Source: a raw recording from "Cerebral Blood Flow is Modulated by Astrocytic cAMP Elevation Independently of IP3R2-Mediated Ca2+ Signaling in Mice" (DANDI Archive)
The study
The authors ask whether a rise in cAMP in astrocytes, the cells that wrap brain blood vessels, changes vessel diameter, and whether this needs calcium release through the IP3 receptor IP3R2. Mouse cortical astrocytes express bPAC, a bacterial enzyme that makes cAMP under blue light, delivered by AAV.

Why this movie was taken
It is one of many recordings, with control mice, IP3R2 knockouts and sensory stimulation as comparisons; it was not chosen for what it shows. A male C57BL/6j bPAC mouse, about 10 weeks old, under ketamine-xylazine, is filmed from above over somatosensory cortex with a one-photon macroscope. A red astrocytic calcium indicator brightens as calcium rises; vessels are dark and single cells are not resolved. Left: fluorescence. Right: smoothed change from the first 14 s (mid-grey none, white brighter, black dimmer; ±36.4%). Blue light is on from 14.2 to 15.2 s; the even flash then is light leaking into the camera. The clip is an excerpt of 0 to 89.4 s, 150 frames about 0.6 s apart, each averaging three raw frames. No scale is recorded. Motion and bleaching are uncorrected; blood volume, movement and bleaching also alter brightness.

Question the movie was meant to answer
Does astrocyte calcium fluorescence change after the blue-light pulse and, if so, when, where and in which direction?

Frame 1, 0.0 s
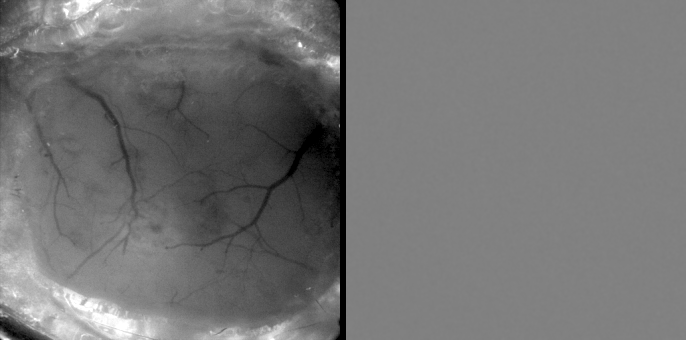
Astrocytes tile the cortex beneath this window, and their endfeet wrap the arterioles, capillaries and venules that feed and drain it. Their indicator gives a diffuse glow summed over many unresolved cells, while the branching pial vessels stand out dark because blood carries no indicator and haemoglobin absorbs light. In other work, receptors coupled to Gq raise IP3, which opens IP3R2 on the endoplasmic reticulum and releases calcium; noradrenaline is a strong trigger. Astrocytes also make cAMP through Gs-coupled receptors, but how far that signal feeds into calcium, and from there to vessel tone, is less settled. Here bPAC lets blue light make cAMP inside the astrocytes directly, bypassing receptors, so any calcium change that follows can be tested against it.

No light has been given yet, and the astrocytes are at rest. The change map is almost uniformly neutral across the cortex, so calcium at this moment lies close to its average over the first 14 s, with no local hot spot or wave. Ketamine-xylazine probably helps keep them quiet, since anaesthesia suppresses astrocyte calcium events in other studies. The glow is uneven across the cortex, but that may reflect expression, illumination or overlying blood, so it does not map calcium level.

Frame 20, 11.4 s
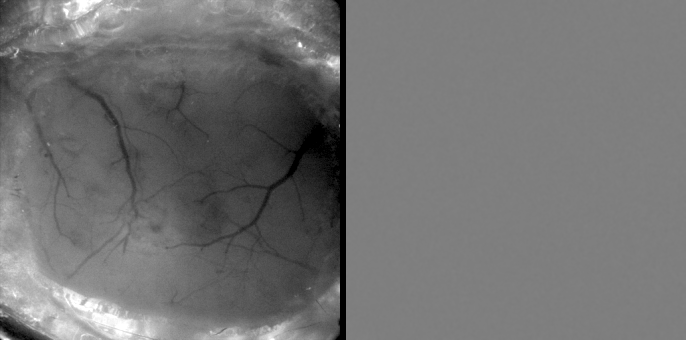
The astrocyte network stays quiet through the whole run-up to the light pulse. From 0 to 11.4 s the change map stays near neutral across the cortex, with no patch brightening, no spreading wave and no signal tracking the vessels. At most there is a very slight, even dimming, which bleaching could explain without any fall in calcium.

Because the reference is the average of these same seconds, a flat map says nothing about the absolute calcium level. It does show that no large, synchronised calcium event arose spontaneously, such as the widespread rises that noradrenaline release triggers in awake mice. Small events in single processes or endfeet could still be occurring, since they would be averaged away here.

The pial vessels keep the same course and show no obvious change in calibre, so blood volume is probably steady too. That gives a stable baseline against which to judge a response to bPAC-made cAMP.

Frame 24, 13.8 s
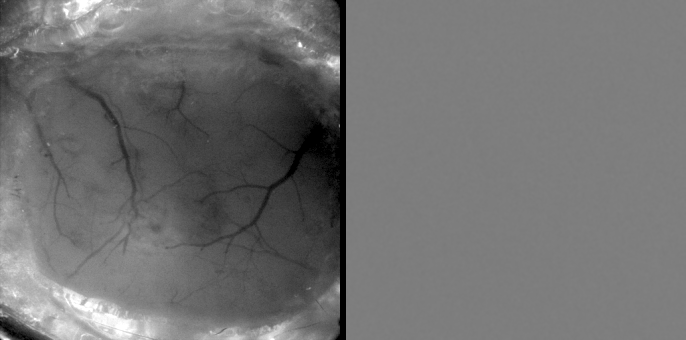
The astrocytes are still at rest in the last moments before the blue light, and nothing visible changed from 11.4 to 13.8 s. The change map stays flat over parenchyma and vessels alike, and the pial vessels keep their course and apparent calibre. Neither a bulk calcium rise nor a large shift in blood volume is under way as the pulse approaches.

This matters for timing. bPAC has low activity in the dark, but in other work its expression raises resting cAMP in some cells (PMC8522238), so cAMP here may already sit a little above normal; this recording carries no cAMP sensor and cannot show it. With no trend already building, a sizeable change that begins after 14.2 s and outlasts the light leak would be hard to put down to a spontaneous event already in progress. A slow, even dimming would remain ambiguous, because bleaching continues throughout.

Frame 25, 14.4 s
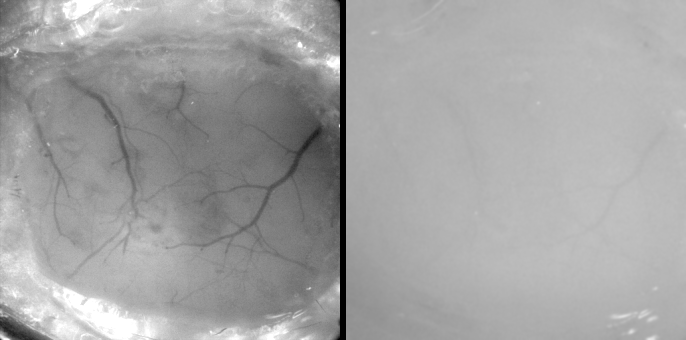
The astrocytes are now under blue light, so bPAC is probably starting to turn ATP into cAMP, though nothing here measures cAMP. In other work, bPAC's flavin-binding domain activates within a fraction of a second, and the enzyme stays active for some seconds after light ends, so cAMP should outlast the pulse.

Astrocyte calcium cannot be read at this moment. The whole field brightens in one frame, including the bone and tissue edge around the cortex, which fits light leaking into the camera rather than a calcium wave that starts somewhere and spreads. The larger pial vessels brighten less than the parenchyma, probably because haemoglobin absorbs the blue light, so their faint dark outlines in the change map are not evidence of dilation or of an endfoot calcium fall. The vessels keep their course and apparent calibre. A calcium response, if there is one, has to be judged once the light is off.

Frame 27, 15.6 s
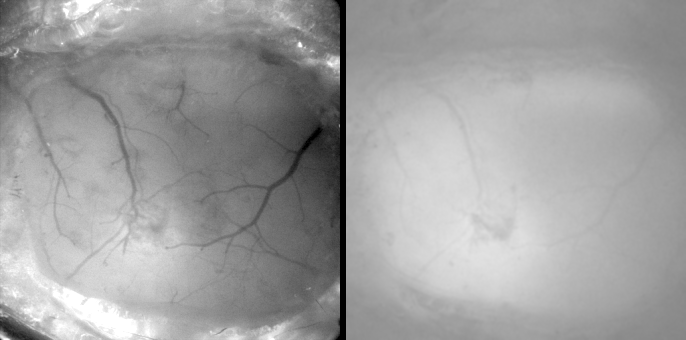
The astrocytes now raise their calcium across nearly the whole exposed cortex, within about a second of the pulse starting. By 15.0 s the brightening is already slightly stronger over cortex than over the bone and tissue above it. At 15.6 s, with the blue light off, the cortex near the branching end of one pial vessel climbs on to about +25%, while the less responsive side holds or slips to about +10 to +16% as the leak disappears. In a control mouse given the same pulse, brightness is back at baseline by this time, so all of this is signal that needs bPAC or accompanies it. Most of the surround falls only partway back toward neutral, so some fluorescence reaches it too.

The rise is weaker in one far corner, perhaps because bPAC or indicator expression differs. No travelling front is resolved, so many astrocytes probably respond together to their own cAMP, although how cAMP reaches calcium stores is not visible.

A small patch beside that vessel's branches brightens less, perhaps from poor expression or overlying blood. The vessels also brighten less but keep their calibre, so lost blood volume is an unlikely cause. Some mApple-based red indicators brighten briefly under blue light without calcium (PMC4846379); the flat control argues against that, if its indicator is comparable.

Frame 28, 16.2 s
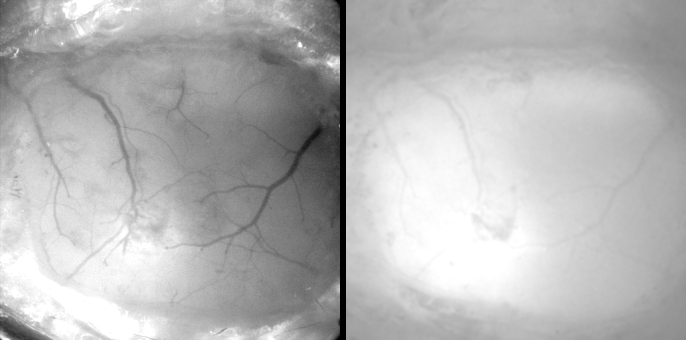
The astrocytes keep raising their calcium a full second after the blue light has gone off, and the rise is still steep. Between 15.6 and 16.2 s the whole exposed cortex brightens further, by about 5 points in the weaker far corner and about 12 in the strongest region. The region just beyond the branching end of the pial vessel reaches the top of the change map's range (about +36%), so its level there is partly hidden. The far corner's astrocytes respond with a smaller rise rather than none. The pattern grows in place, without a visible front.

Growth in darkness suggests a signal stored inside the cells. bPAC probably still makes cAMP, which in other cells sensitises IP3 receptors, IP3R2 included, to IP3 (PMC5471599). If that happens here, cAMP would amplify release wherever some IP3 is already present, but only the knockouts can test it. The surrounding bone and tissue also brighten strongly, to about +15% above the cortex, which is as much as the far corner. Light scattered from the cortex, or expressing tissue beneath, could do that, so percentages near the edge are not pure local calcium. The patch beside the branches still brightens less, and the pial vessels show no clear calibre change, so calcium rises before any vessel response resolvable here.

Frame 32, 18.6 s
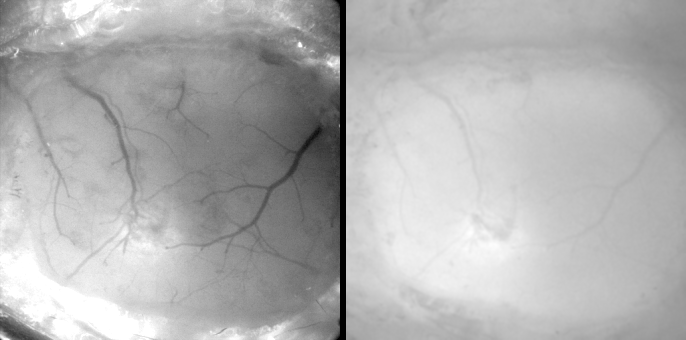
The astrocytes reach their calcium peak and begin to recover. Over most of the cortex the signal tops out at 16.8 s, roughly 1.6 s after the blue light ends, when the area at the top of the change map's range is widest; the fluorescence image puts the strongest region near +40%. The periphery, including the weaker far corner at about +17%, peaks one frame later at 17.4 s. That small lag from centre to edge could reflect a weaker light dose there, and although a very fast spread cannot be excluded, no front is seen. The response then fades across the cortex through 18.6 s but stays well above baseline. Astrocytes around the vessel's branching end stay brightest mainly because their peak was higher: that region and the weaker cortex opposite have both kept about 80% of their peak.

In other work, cAMP-gated currents evoked through bPAC peak within about 1.2 s and take some 10 s to halve (PMC8522238), so cAMP is probably still raised while calcium falls. Pumps returning calcium to stores or out of the cell, IP3 receptor inactivation or store depletion could each explain that. Added blood volume could also dim the signal, but the pial vessels show no clear calibre change.

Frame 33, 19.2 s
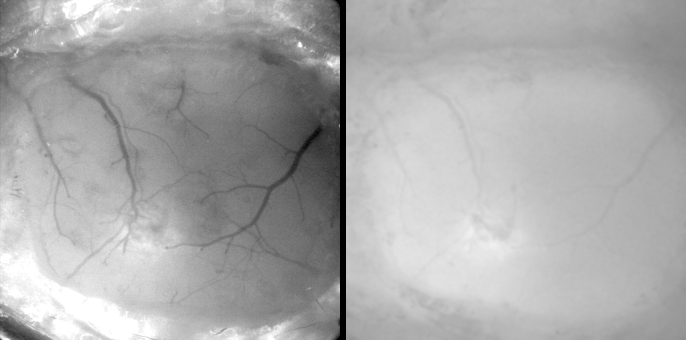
The astrocytes keep lowering their calcium together, and the fall is quick enough to see across nearly the whole cortex within 0.6 s. The cortex remains well above baseline, and the area around the vessel's branching end is still the brightest. The decline follows the pattern of the rise, with no retreating edge, which would fit astrocytes in every region clearing calcium at the same time, with SERCA and plasma-membrane pumps now outpacing release.

The patch beside the branches stays weaker and shows no late rise of its own. It has risen and fallen with its surroundings, so its astrocytes, or the light reaching the camera from them, give a smaller response rather than a delayed one.

The pial vessels' outlines fade in the change map as the surrounding cortex falls toward their level, which need not mean any vascular change. Their calibre still shows no clear shift, though slight blood-volume dimming cannot be excluded.

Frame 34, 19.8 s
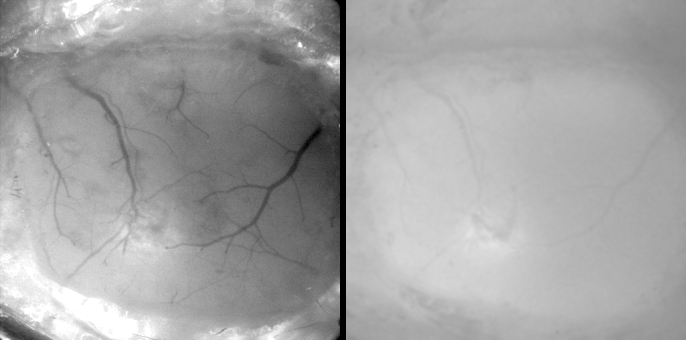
The astrocytes go on clearing calcium, and the fall from 19.2 to 19.8 s continues the same smooth decline. The whole cortex dims again but stays above baseline, so release has probably dropped below the rate of pumping without necessarily stopping. The indicator's own calcium unbinding may also slow the visible decay.

Bleaching is an unlikely main cause, because this loss within one frame interval exceeds the slight drift across the whole pre-pulse baseline. Astrocytes around the vessel's branching end remain the brightest and fade in place, and the patch beside them stays weaker, so the regional differences outlast the peak.

Whether each astrocyte clears only its own calcium cannot be told: single cells are unresolved, and rapid exchange through gap junctions could also leave no moving edge. The pial vessels keep their apparent calibre, but added capillary blood, too fine to see here, could contribute to the dimming.

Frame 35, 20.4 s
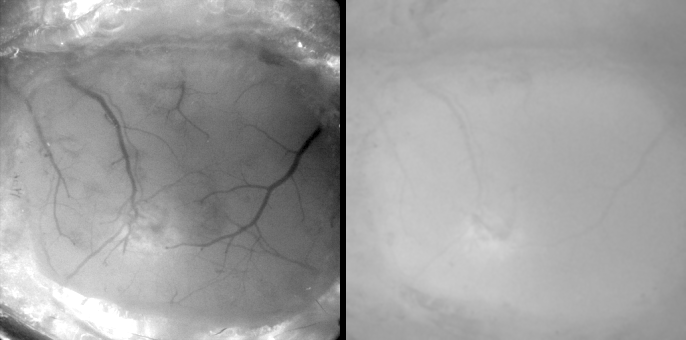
The astrocytes keep bringing calcium down, and by 20.4 s, about 5 s after the blue light ended, the cortex has dimmed a little further but is still above its pre-pulse level. The decline continues smoothly from the peak near 16.8 s with no second rise, so up to now this looks like one synchronised calcium transient rather than repeated release. If cAMP is still raised, as bPAC's slow shut-off in other work suggests, calcium is not simply following it. Release may have adapted or stores may have partly emptied, but nothing here separates these.

The less responsive side of the cortex now lies closer to baseline, while astrocytes around the vessel's branching end stay brightest. Both dim in place, so the regional difference persists without any visible spread. The pial vessels show no clear calibre change, although a small rise in capillary blood could still add to the dimming.

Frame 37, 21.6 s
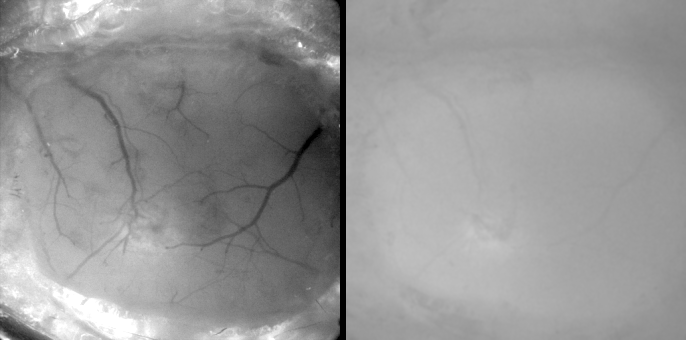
The astrocytes are still clearing calcium about 6 s after the blue light ended. The cortex dims in each step from 20.4 to 21.6 s and remains clearly above its pre-pulse level, by about 17% near the vessel's branching end and 8 to 10% on the less responsive side. The strongest region passed half its peak at about 21 s, roughly 4 s after the maximum, so recovery is only partial. Pumping probably still outpaces a reduced release, and slow unbinding of calcium from the indicator may stretch the tail.

Astrocytes around the vessel's branching end remain the brightest, but their lead over neighbouring cortex is shrinking. That fits a larger response decaying in place, without needing a separate, sustained calcium source there.

The bone and tissue above the cortex are raised by about 8%, as much as the less responsive cortex, and fade alongside it. Fluorescence scattered from the cortex, or from expressing tissue beneath the rim, is the likely reason. A lasting shift in illumination after the flash is less likely, because a control mouse shows none. Near the edge, then, the full brightness change should not be read as local calcium alone. The pial vessels show no clear calibre change.

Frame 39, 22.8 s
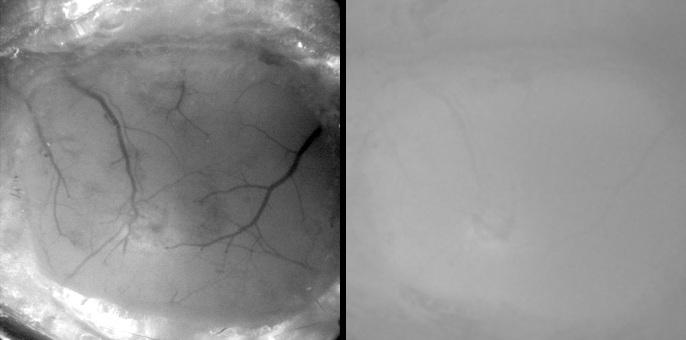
The astrocytes keep lowering calcium, but about 7.6 s after the blue light ended they have still not returned to rest. From 21.6 to 22.8 s the cortex dims slightly in each step and stays above its pre-pulse level. The bright area around the vessel's branching end shrinks to a faint remnant as its lead over neighbouring cortex narrows. That continued convergence is what one transient decaying everywhere would give, and it makes a lasting local calcium source less likely.

The fall is now gentle, as expected if pumps slow when less calcium is left to clear, though a low level of continuing release driven by residual cAMP would look similar. The surrounding bone is fading too, so part of the remaining elevation may not be calcium.

The pial vessels keep their apparent calibre. Small changes in arterioles or capillaries would escape this view, so the movie does not rule out a vascular response.

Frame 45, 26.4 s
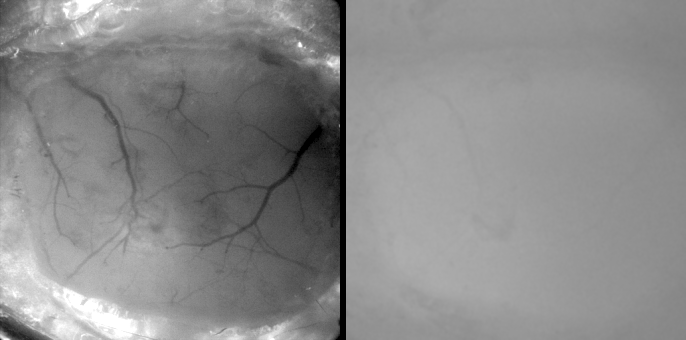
The astrocytes have moved from fast recovery into a slow tail, and about 11 s after the blue light ended their calcium signal is still above its pre-pulse level, by about 12% on the branching vessel's side and 4 to 6% on the less responsive side. From 22.8 to 26.4 s the cortex dims only slightly, far less than in the first seconds after the peak. The small bright remnant right at the vessel's branches merges into its surroundings by about 25 s, so it marked a larger transient rather than a lasting calcium source of its own. Roughly 30% of the peak remains across strong and weak regions alike, so the tail is a shared phase of the response.

Pumps clearing the last excess calcium could produce this tail, as could weak release sustained by residual cAMP. Slow recovery of a blue-light-altered indicator is a third possibility, since mApple-based red indicators can photoswitch (PMC4846379), but a control mouse given the same pulse shows no such tail. The bone and tissue above the cortex are still raised by about 5%, like the weaker cortex, so scattered light contributes near the edge.

The small patch beside the branches stays slightly dimmer than its surroundings, consistent with a weaker response or overlying blood. The pial vessels keep their apparent calibre.

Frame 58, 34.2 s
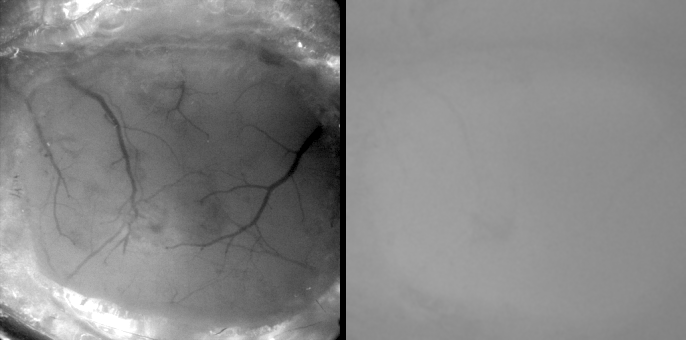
The astrocytes stay in the slow tail, and 19 s after the blue light ended their calcium signal has still clearly not returned to its pre-pulse level: about 9% remains on the branching vessel's side and 3 to 5% on the other. From 26.4 to 34.2 s the cortex dims slightly and almost smoothly, with no second rise, local hot spot or wave. If cAMP is still raised, it is not setting off another synchronised calcium release large enough to see here.

Pumps probably continue to clear the excess, but the fall is now so slow that bleaching, set aside as a main cause during the steep decline, could supply a real share of it. The bone and tissue above the cortex remain raised about as much as the weaker cortex, so the residual there is not a clean measure of local calcium.

The less responsive side still lies closest to baseline, and the pial vessels' traces in the change map fade as the surrounding tissue approaches their level. The vessels keep their apparent calibre, so that fading is no sign of constriction or dilation.

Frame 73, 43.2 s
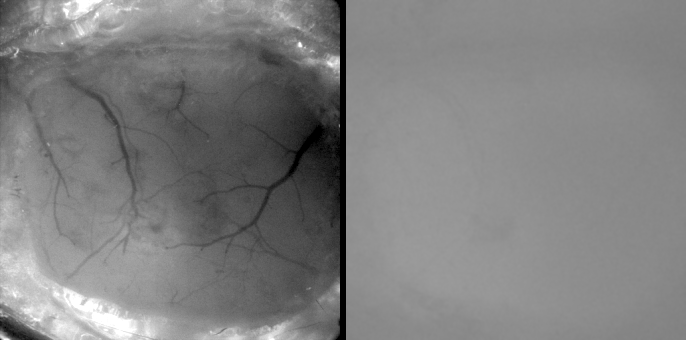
The astrocytes keep recovering slowly, and 28 s after the blue light ended they have not yet reached rest. From 34.2 to 43.2 s the signal on the branching vessel's side falls from about 9% to 7% above its pre-pulse level, still a sixth of its peak, and the far corner from about 3.4% to 2.7%. There is no second rise, no wave and no dip below baseline. Regional differences are narrowing as the transient runs out.

The patch beside the vessel's branches also blends further into its surroundings. Its contrast shrinks along with the response, which fits a smaller share of the same transient better than a separate, growing local increase in blood.

Pumps have probably cleared most of the extra calcium. Bleaching pulls in the same direction at this slow rate, so the signal's approach to baseline does not date the calcium recovery exactly. The pial vessels keep their apparent calibre, and whether cAMP is still raised cannot be read here.

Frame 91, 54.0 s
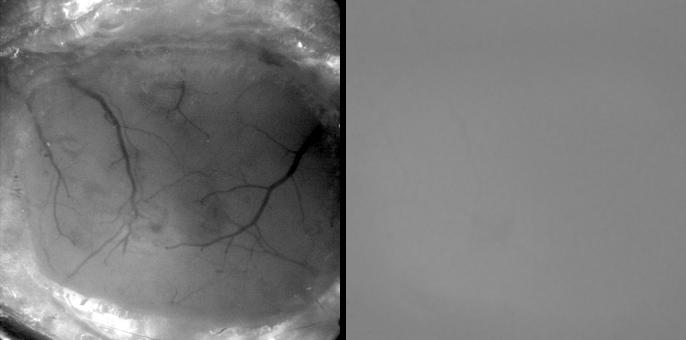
The astrocytes are still on their way back to rest. Nearly 39 s after the blue light ended, the signal on the branching vessel's side is about 4% above its pre-pulse level, down from about 7% at 43.2 s, and the less responsive side is 1 to 2% above. The bone and tissue above the cortex have come closest to baseline. No second rise, wave or undershoot appears, so any cAMP that remains is not driving another widespread release visible here. Bleaching lowers the whole field at the same time, so the true calcium excess may be somewhat larger than these figures, and the return cannot be timed precisely.

The small patch beside the vessel's branches stays faintly dimmer at 54.0 s, by about 1%, while the cortex around it is still raised. Its contrast has kept shrinking with the transient, so a weaker share of the same response is enough to explain it, though a slight local increase in blood could add to it. Thin vessel outlines in the change map vary from frame to frame, and the pial vessels show no clear calibre change.

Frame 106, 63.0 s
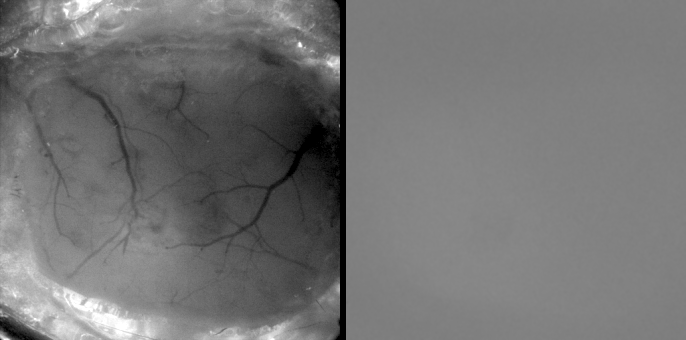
The astrocytes of the less responsive cortex are back at their pre-pulse signal nearly 48 s after the blue light ended, within about 1%. Those on the branching vessel's side still keep about 2%, down from about 4% at 54.0 s. The last excess fades smoothly, with no second rise, wave or clear undershoot. The bone and tissue above the cortex have already slipped about 1% below their reference, which shows that a slow downward drift is at work. Such drift, probably bleaching, could hide a small remaining calcium elevation elsewhere, so reaching the reference does not prove that pumps have fully restored rest. If bPAC-made cAMP has also decayed, as other work would suggest by now, nothing here reports it.

The small patch beside the vessel's branches loses more of its contrast as the surrounding cortex nears baseline, as expected if its response was a smaller share of the same transient. A slight blood increase that subsided remains possible. The pial vessels keep their apparent calibre.

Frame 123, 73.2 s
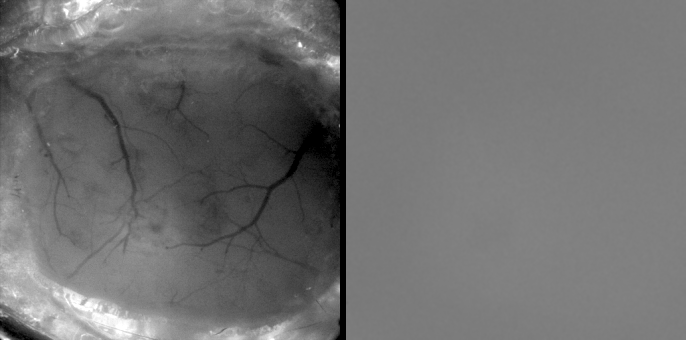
The astrocytes stay quiet, and 58 s after the blue light ended their signal crosses the pre-pulse level: it lies within about 1% of it everywhere, and about 1% below it over part of the branching vessel's side and along the cortex's upper margin. From 63.0 to 73.2 s the more responsive side loses about 2% and the less responsive side under 1%, with no second rise, hot spot or wave. So the pulse was followed by one large transient, and any remaining cAMP has not set off another widespread release visible here.

The last drift need not be falling calcium. Bleaching would keep lowering the signal after pumps had restored rest, and could carry it below the reference without a true calcium undershoot. That makes the moment of crossing baseline a poor measure of recovery time. The faster loss where the response was largest could be the end of the calcium tail, or simply stronger bleaching where there is more indicator.

The small patch beside the vessel's branches remains just detectable, too faint to separate slight blood or tissue shifts from expression. The pial vessels keep their apparent calibre.

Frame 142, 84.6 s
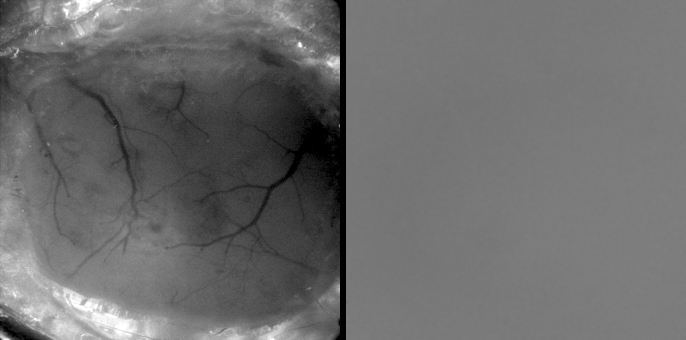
The astrocytes remain quiet almost 70 s after the blue light ended, with no second rise, hot spot or wave from 73.2 to 84.6 s. Their signal keeps slipping, unevenly: the cortex on the side of the branching vessel drops about 2%, to 2 to 3% below its pre-pulse level, while the opposite side loses about 1% or less.

Bleaching remains the simplest cause of the overall drift, and it could differ across the cortex if illumination or indicator expression does. A control mouse, with no calcium transient to recover from, loses more than this by the same time. A small calcium undershoot, as pumps and stores readjust, or slightly more capillary blood could also contribute, and this movie cannot separate them. The pial vessels on that side keep their apparent calibre, so there is no visible sign of delayed dilation or constriction, though small changes would be missed.

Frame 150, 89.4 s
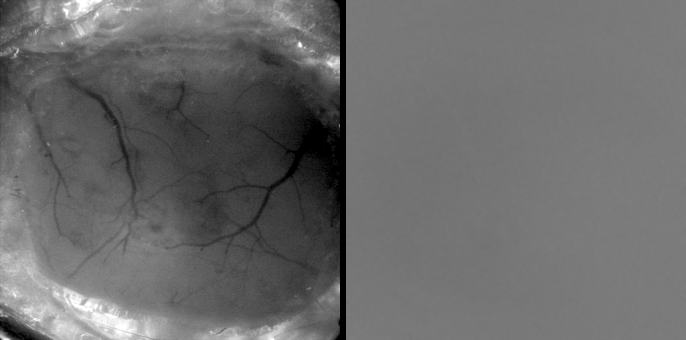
The astrocytes end the clip without a second calcium rise, hot spot or wave from 84.6 to 89.4 s, about 74 s after the blue light ended. The cortex on the branching vessel's side is still drifting down and finishes about 3% below its pre-pulse level, against 1 to 2% on the other side. The dip is real in the signal but weak evidence for a calcium undershoot, because a control mouse without a transient fades by about 8% over the same time. Bleaching or slightly more blood would explain it.

Over the whole clip, the pulse was followed by one widespread rise that peaked near 16.8 s, at up to about 40%, halved within some 4 s, then faded over tens of seconds. That fits bPAC-made cAMP triggering a transient calcium release that pumps then cleared. The one control recording compared shows the flash and then no rise, which argues against a direct effect of light on the indicator or tissue. The route, including any role for IP3R2, must be tested in the knockouts. The pial vessels keep their apparent calibre, though small diameter changes would escape this view.

